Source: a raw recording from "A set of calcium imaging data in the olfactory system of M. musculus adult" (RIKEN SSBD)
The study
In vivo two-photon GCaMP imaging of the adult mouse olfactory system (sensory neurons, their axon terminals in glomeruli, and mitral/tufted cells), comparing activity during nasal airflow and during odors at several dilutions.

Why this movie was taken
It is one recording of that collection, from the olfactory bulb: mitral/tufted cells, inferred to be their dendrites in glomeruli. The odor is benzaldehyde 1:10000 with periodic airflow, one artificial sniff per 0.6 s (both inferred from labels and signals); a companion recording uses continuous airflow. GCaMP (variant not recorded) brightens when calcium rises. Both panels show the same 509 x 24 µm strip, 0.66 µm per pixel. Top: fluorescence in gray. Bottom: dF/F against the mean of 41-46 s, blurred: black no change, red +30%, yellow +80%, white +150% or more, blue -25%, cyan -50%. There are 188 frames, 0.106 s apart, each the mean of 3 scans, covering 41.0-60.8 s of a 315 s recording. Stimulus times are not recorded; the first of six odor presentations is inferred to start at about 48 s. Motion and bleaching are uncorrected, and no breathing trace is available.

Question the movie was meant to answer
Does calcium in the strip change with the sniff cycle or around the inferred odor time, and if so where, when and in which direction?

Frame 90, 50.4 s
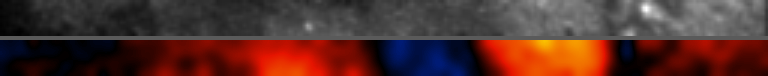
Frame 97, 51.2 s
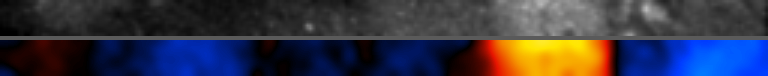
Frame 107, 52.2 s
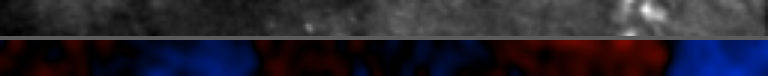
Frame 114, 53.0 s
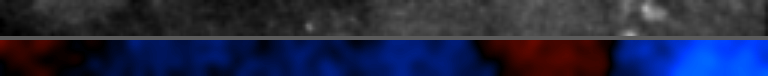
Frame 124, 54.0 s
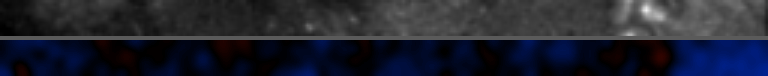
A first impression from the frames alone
One domain goes through excitation, loss of its sniff response, then a sniff response two to three times larger that lasts seconds. This domain joins the first two surges (about 80 and 70%), then shows no sniff peak at 50.6-51.8 s and sits 5-16% low. Its sniff peaks then return at 28-30% (52.5 and 53.2 s), against about 11% before odor, and are still about 18% at 60.3 s. Simple adaptation explains the loss but not the overshoot. Simple lateral inhibition explains loss and release but not an enhancement of about 8 s. A lasting gain change for airflow input after brief odor would be notable. Lingering odorant, receptor overshoot, reduced presynaptic inhibition and dendritic plasticity all remain possible.

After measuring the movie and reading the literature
Brief odor first weakens, then boosts, airflow responses
In one glomerulus-sized patch of a mouse's smell center, during one odor event, two odor bursts were followed by about a second with little response to sniffed air, and then by several seconds in which each sniff gave a response up to about one and a half times the normal size.

First the limits. This is one domain, one odor event and one movie with sniff pulses. The other five presentations, other dilutions and sensory terminals could not be tested.

Seen. A patch about 55 µm wide follows each artificial sniff very regularly before odor, with a peak-to-trough swing of 21%. It joins two odor surges at 49.55 and 50.08 s, then sits about 11% low for roughly 1.2 s with a third of its usual swing. From 52.5 s its sniff responses return at 1.54 times the old swing over four cycles, falling to 1.18 at 58-61 s with a time constant near 6 s. Thirteen of 14 later cycles exceed the largest of 13 before odor. The first reader had the sequence right, but 'two to three times' is peak height above the mean; the swing grew 1.5-1.6 times.

The change is not strip-wide. C, D and the bright structures keep their amplitude; F, also odor-driven and suppressed, recovers without overshoot. One measurement speaks against a change unique to this patch: E, the most odor-driven domain, raised its weak rhythm 1.5-1.7 times at 52.5-57 s, above its own earlier range. The gray and color panels agree, so the display did not create the effect, and averaging three scans cannot raise one domain alone.

The continuous-airflow companion has no sniff rhythm. There the same patch shows two surges, then a level 6% low, then 4% high. So the slow sequence repeats in 1 of 1 other movie; the sniff enlargement has been seen once.

Inferred. The enlarged sniffs peak at the ordinary time in the cycle, whereas the two odor surges came about 50 ms earlier, and troughs nearly return to the old level. This favors raised drive or excitability acting on the airflow response. It is modest evidence, since only two odor peaks were available. Lingering odor (supported by E), receptor-neuron rebound and indicator nonlinearity remain possible. Lateral inhibition and plasticity are untested, and mitral/tufted calcium cannot locate the change.

Known. The source paper was not reachable. The nearest paper opened, PMC13066794, reports persistent OFF activity in mouse mitral/tufted glomeruli, with suppression after odor and rebound after suppression. What remains new is a boosted airflow-locked response in a glomerulus that the odor had first excited and then suppressed. I score it as a new case of a known kind. The other five presentations are the decisive next test.

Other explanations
1. Lingering odorant (about 25%). For: E has an odor tail of 18% at 52.4 s and its rhythm stays 1.5-1.7 times normal to about 57 s, with an excess phase (-37 to -56°) between its odor (-23°) and airflow (-78°) phases. Against: B has a suppressed gap first, and B's boosted peaks keep airflow timing. Not excluded.
2. Sensory-neuron or terminal rebound after adaptation: about 30%, counted within the best explanation; not separable here.
3. Nonlinear GCaMP on a raised resting level (about 10%). For: the level rises under continuous airflow. Against: troughs near the old baseline (-8.2 against -10.4%). Not excluded.
4. Stronger airflow or a brain-state change (about 3%). Against: C, D and V unchanged, F reduced.
5. Motion, focus, bleaching, or display (about 2%). Against: a landmark at about 190-240 µm moved on average 0.25 pixel or less; gray and color panels agree. Registration of the bright far-end structures was unreliable (SD 2-3 pixels). Focus was not measured directly.
6. Lateral inhibition from E as the cause of the loss: E's third surge, 50.6 s, falls in the loss. Untested; self-inhibition or adaptation fits as well.

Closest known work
Nearest: PMC13066794 (opened at matching passages). Mouse mitral/tufted glomeruli and locust projection neurons have odor OFF responses that invert the ON pattern and persist for seconds; it names suppression after odor offset and rebound excitation after suppression during odor. Same: signal type, suppression of an odor-driven unit, seconds-long after-effect. Left as new: an ON-excited glomerulus that is suppressed and then overshoots, expressed as a larger airflow-locked response; not found in the passages read.
PMC8059884 (opened at passages): facilitating, adapting and suppressive glutamate input during successive odor inhalations. Differs: during odor.
PMC8578712 (opened at passages): synaptic block reduces adaptation of that input; no matching overshoot in passages read.
PMC4585128 (opened at passages): responses reduced for minutes after 30 s of odor, the opposite sign.
PMC6397952 (opened at passages): OFF-like responses to concentration decrements.
PMC3610170 (opened at passages): apparent OFF responses from sniff bursts; artificial airflow and unchanged neighbors argue against that.
PMC13116878 (opened at passages): basal map partly airflow-driven; no brief-odor overshoot in passages read.
PMC7378796 (abstract opening only): respiration locking.

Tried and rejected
Whole-strip gain drift: rejected, C, D and V unchanged and F lower. Random large sniffs before odor: rejected for B (0.93-1.03 before). Excerpting or averaging: each frame is the mean of 3 scans, giving 5.65 frames per sniff, which could blur single peaks but not raise a four-cycle amplitude by half in B and not in C, D, V or F; no repeated frames, no gray saturation. The excerpt does limit the claim to one of six presentations. Optical thickness of the plane and out-of-focus light were not measured. Color clipping: only E reaches the color limit. Color-map artefact: gray panel agrees. My first color inversion had wrong knots; fixed in a check. Spill from a neighbor: the ratio is uniform across B. Hidden sniff rhythm in the continuous movie: none, about 3% of power before and after. My first draft dismissed E and gave a 0.1 s timing difference; a check corrected both.

